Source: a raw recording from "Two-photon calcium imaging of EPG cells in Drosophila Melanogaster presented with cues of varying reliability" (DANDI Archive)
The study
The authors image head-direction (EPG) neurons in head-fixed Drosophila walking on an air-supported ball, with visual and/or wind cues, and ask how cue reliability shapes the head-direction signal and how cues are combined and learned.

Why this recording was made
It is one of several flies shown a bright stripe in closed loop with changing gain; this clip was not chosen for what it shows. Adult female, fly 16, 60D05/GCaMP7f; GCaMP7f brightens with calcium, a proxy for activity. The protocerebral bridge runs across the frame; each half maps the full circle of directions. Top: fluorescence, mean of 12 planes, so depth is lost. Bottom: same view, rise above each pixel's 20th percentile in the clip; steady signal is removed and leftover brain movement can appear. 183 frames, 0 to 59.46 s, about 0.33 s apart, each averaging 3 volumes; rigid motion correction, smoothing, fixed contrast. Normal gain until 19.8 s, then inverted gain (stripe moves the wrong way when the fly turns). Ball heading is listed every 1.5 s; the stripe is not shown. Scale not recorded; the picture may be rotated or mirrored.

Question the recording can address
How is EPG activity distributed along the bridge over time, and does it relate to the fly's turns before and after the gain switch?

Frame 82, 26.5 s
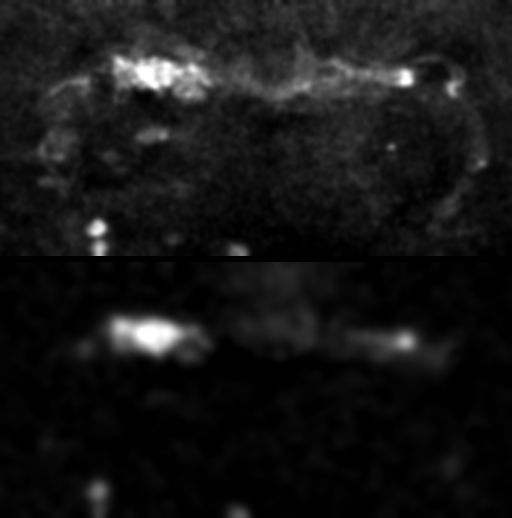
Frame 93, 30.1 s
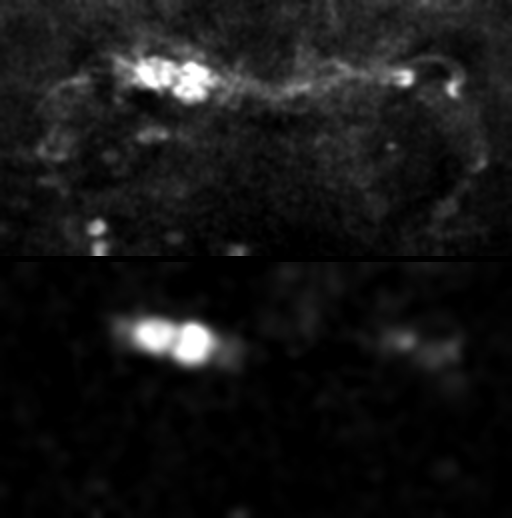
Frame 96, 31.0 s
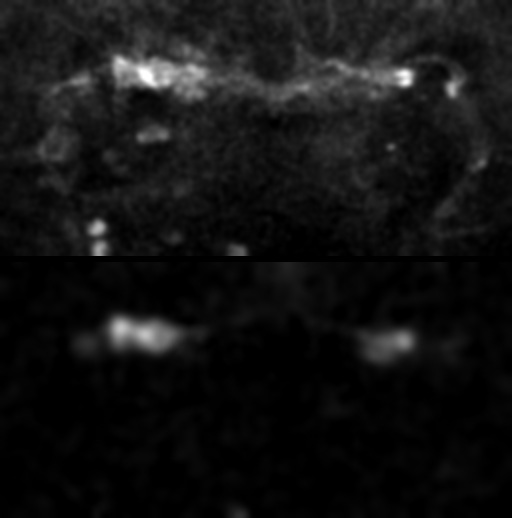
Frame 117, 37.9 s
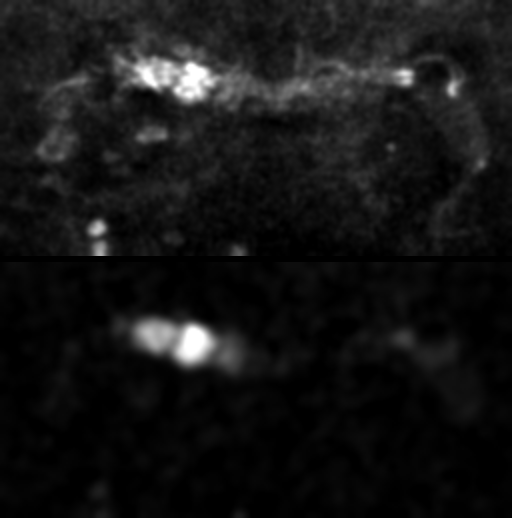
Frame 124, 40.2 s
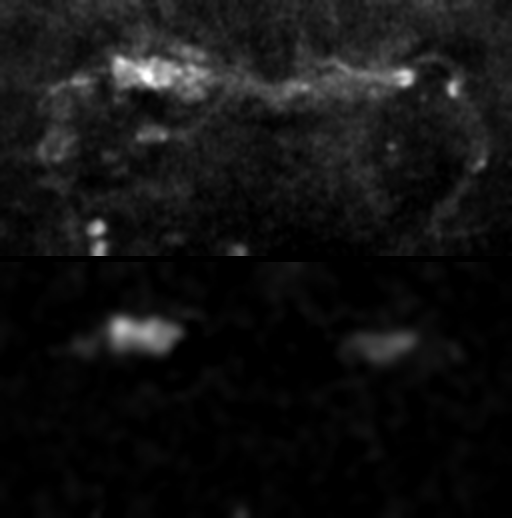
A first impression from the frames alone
Possible split bump: two separated active patches in each half as the bump fails. Seen: at 35.6 s one half has a patch near its lateral tip and another in its mid-half glomeruli, with a dimmer glomerulus between. The other half also has two patches with a gap. The dim glomerulus was brighter at 34.0 s, so the dip is not simply weak labelling. Known: broad inhibition normally allows one bump. Inference: a matching split in both halves is what two simultaneous headings would give, perhaps one from self-motion and one from the stripe, once weak output no longer enforces a single winner. The notes call this a backward slide followed by dimming.

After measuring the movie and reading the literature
Apparent split compass bump is uneven glomerulus brightness
For one to two seconds the fly's compass signal looks split in two on each side of the bridge, but once each segment is corrected for how brightly it can glow the gap is no longer detectable, leaving one wide, fading patch or two patches too close to tell apart.

First, what could not be tested: single volumes, single planes and stripe position are not available, so fast jitter, depth movement and the stripe-versus-self-motion account stay open. One event in one fly was examined.

Each half of the bridge normally carries one EPG bump. At frames 107-112 the display shows two patches per half as the bump fails. In raw dF/F the gap is above noise: 0.77, 0.44, 0.67 across L7-L6-L5 and 0.52, 0.21, 0.38 across R3-R4-R5 at frame 110. A dip over 20% in both halves is present in 3 of 6 flagged frames.

The gap falls on weakly responding bins, L6 and R4. With gain and baseline per bin fitted from the rest of the clip, both-half dips remain in 0 of 6 frames, in 0 of 500 bootstraps and with later-frame gains. A single-peaked profile put back through the gains returns the dips as observed, though this is partly circular. The dips vanishing is one of the reader's own refutation criteria. The display causes it: subtracting a baseline does not equalise brightness.

Evidence against my reading: a standard von Mises bump does not reproduce the dips at 109-110 or on the right at all; averaging ordinary bump positions gives a left dip but no right dip, and running means of ordinary frames give none in both halves; two fixed-width bumps fit 107, 109 and 110 better. That fit is unspecific (27 of 183 frames), and frames 108, 111 and 112 do not share it. But a pair about 110 degrees apart would rarely show a dip (1-7% of frames), so two merged bumps are not excluded. I give them 15%.

What is seen after correction is a plateau that fades (0.77 to 0.35) and broadens (kappa 0.8 to 0.5). Noise does not explain this width (0 of 300 simulations), nor does in-plane movement (at most 0.3 px) or a calcium tail. Averaging three volumes could, if one bump jittered. Why it fades is untested: the fly was barely turning, but amplitude follows turning clearly in only 2 of 4 other movies and width does not follow it consistently.

Nearest paper: PMC12321575, the source, which fits one curve per time point and drops poor fits; I found no split bump in the passages read. Nothing is left that I can claim as new. Verdict: the gap is most likely a brightness artefact on a real broadening and fading; one bump is likelier than two, but not proven.

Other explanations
1. Two unresolved bumps about 100 degrees apart (about 15%). For: dBIC 15-19 at 107, 109, 110; fitted pairs agree between halves at 109 (left 90/-160, right 90/-170 degrees); points 1-2 under 'Against' above. Against: 3 of 6 flagged frames (108, 111, 112) do not prefer two strongly (dBIC 1.3, -2.7, -8.4); the test passes dBIC 6 in 27 of 183 frames, 24 of them outside the event, with 53, 54 and 147 scoring higher; the later bump (frame 117, about 210-240 degrees) matches neither component (190-200, 85-115). Power: a pair 110 degrees apart would show a both-half dip in only 1-7% of frames at kappa 1.2-1.8, so losing the dip is not evidence against this rival.
2. One bump jittering faster than the 0.33 s frame (about 12%). Cannot be tested without single volumes. L7 and L3 rise together from frame 106 to 107 (0.65 to 0.76; 0.17 to 0.44 dF/F).
3. Calcium tail of the slide (under 3%). L3 falls 1.39 to 0.14 in three frames (101-104), then rises 0.02 to 0.49 (105-109).
4. In-plane movement (under 2%): at most 0.3 px. Movement in depth cannot be tested in a mean of 12 planes.

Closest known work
Nearest: PMC12321575 (opened, passages). Same experiment; width and amplitude vary with cue, early inverted gain is unpredictable. Differs: averages and single-bump fits, no event of this kind in what I read. Left as new: nothing that I can show.
PMC11365315 (opened, passages): model, weighted averaging for small cue conflict and winner-take-all for large; no recording.
PMC5440168 (opened, passages): one E-PG bump per bridge half.
PMC12724720 (opened, passages): amplitude against rotational speed for GRAB sensors, not EPG calcium.
Recalled, not opened: earlier work on competing EPG bumps.

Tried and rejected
Percentile normalisation (same result, replaced by fitted gains). One- versus two-bump BIC (fires in 27 of 183 frames). Loss of the dip as proof of one bump (power too low near 110 degrees). Position-averaged control (left dip in 2 of 3 ranges, right dip in 0 of 3). Pausing as cause (2 of 4 other movies). Bump versus heading at 1.5 s sampling (-0.47 before, -0.22 after the switch), too coarse. First attempts in checks stopped on script errors and were rerun (35, 36).

